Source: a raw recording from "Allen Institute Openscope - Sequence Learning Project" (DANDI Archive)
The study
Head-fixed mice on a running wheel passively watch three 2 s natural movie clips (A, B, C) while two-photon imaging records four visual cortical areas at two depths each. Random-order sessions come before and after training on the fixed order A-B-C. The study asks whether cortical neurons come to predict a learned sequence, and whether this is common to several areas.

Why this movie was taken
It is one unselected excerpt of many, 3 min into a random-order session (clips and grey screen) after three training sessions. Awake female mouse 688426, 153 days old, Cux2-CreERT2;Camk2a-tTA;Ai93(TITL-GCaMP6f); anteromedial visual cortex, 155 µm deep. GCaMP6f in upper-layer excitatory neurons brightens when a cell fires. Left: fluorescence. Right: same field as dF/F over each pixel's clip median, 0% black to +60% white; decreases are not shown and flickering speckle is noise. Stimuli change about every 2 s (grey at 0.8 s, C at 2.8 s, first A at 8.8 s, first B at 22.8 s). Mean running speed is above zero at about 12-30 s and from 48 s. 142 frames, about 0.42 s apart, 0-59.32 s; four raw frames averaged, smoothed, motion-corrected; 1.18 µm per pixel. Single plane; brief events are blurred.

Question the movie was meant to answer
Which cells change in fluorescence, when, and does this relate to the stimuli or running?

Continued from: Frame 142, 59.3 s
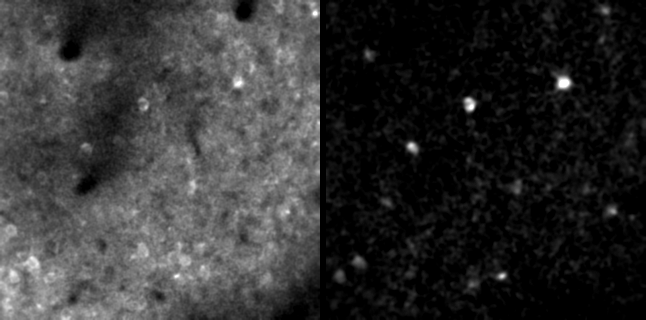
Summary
Layer 2/3 excitatory neurons in anteromedial visual cortex integrate visual, feedback and behavioural-state input. Spiking admits calcium, and GCaMP6f reports it as a flash that outlasts the spikes. In this movie, firing was sparse and kept passing between small groups: of 79 clearly active sites, mostly somata, about three were active at a time and never more than ten. One neuron was saturated at 0.0 s and nearly at baseline by 0.8 s, and another burst at 1.7 s, deep in an unbroken grey screen. Clip C (2.8 s), first A (8.8 s) and first B (22.8 s) brought no broad activation.

During running (about 12-30 s and from 48 s) roughly twice as many cells were active as at rest, but the sheet still fell almost silent at 28.6 and 54.7 s. At rest, firing continued, with a quiet stretch around 34-37 s, a joint burst at 37.4 s and co-active bouts at 41.7 and 47.5 s. During the second run, strong bursts at 55.5-58.5 s led to a final co-activation at 59.3 s. Several bursts also filled processes, probably dendrites. Some neurons recurred, such as an upper neuron at 11.4, 25.2 and 55.5 s.

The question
Partly. The movie clearly shows which cells brighten and when. Firing is weakly tied to stimulus timing: new activity starts most often 0.4-0.8 s after a stimulus change (2.3 cells per frame, against 1.3-1.5 otherwise), including changes to grey, more than expected by chance (p about 0.03). This peak was clear in one other anteromedial recording checked, from a resting mouse, and weaker in two more. It is not tied to clip identity: over five to nine showings of each clip, identity explained no more of the activity than shuffled labels.

Running does not switch the sheet on or off, since cells fire strongly at rest (0.0, 31.6, 47.5 s). Yet on average 4.0 cells were active while running and 2.2 at rest. With only two running bouts this is suggestive, and other work found that anteromedial activity more often falls with running speed during stimuli (PMC8967903). Decreases are hidden and single spikes are often missed in this mouse line (PMC8060029), so suppression and sequence prediction cannot be judged.

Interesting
1. The upper neuron began all five of its later bursts (11.4, 25.2, 39.1, 43.3, 55.1 s) 0.2-0.6 s after a stimulus change, in grey, A and C, and was silent in four other C clips. By contrast, a vessel-shadow neuron rose late in a stimulus each time (6.7, 16.4, 20.6, 46.7, 50.1, 52.6, 58.5 s). They may signal change and elapsed time. I am fairly confident of the timings, less so of the meaning, because both were picked from many cells. Longer recordings with jittered stimulus durations would test it.

2. In strong bursts, processes light up with the soma and fade first (25.7-26.9, 55.5-56.4 s). Back-propagating spikes may carry calcium into dendrites that clear it quickly. The order is clear, but detection limits could contribute to it and the mechanism is inferred. Faster imaging of sparsely labelled cells, with somatic recording, would test it.

3. Some distant neurons fire together repeatedly. A triangular soma and one beside the lower vessel, about 100 µm apart, were co-active at 2.1, 14.3, 18.5, 32.4 and 38.3 s, and an upper-right and a right-edge soma at 31.6, 37.4 and 41.7 s, at different clips and grey. Shared input is likely. The first pair exceeds shuffled expectations (p about 0.02); the second is borderline. The whole session's correlations, in grey and in each clip, with pupil size removed, would show whether these are stable ensembles.

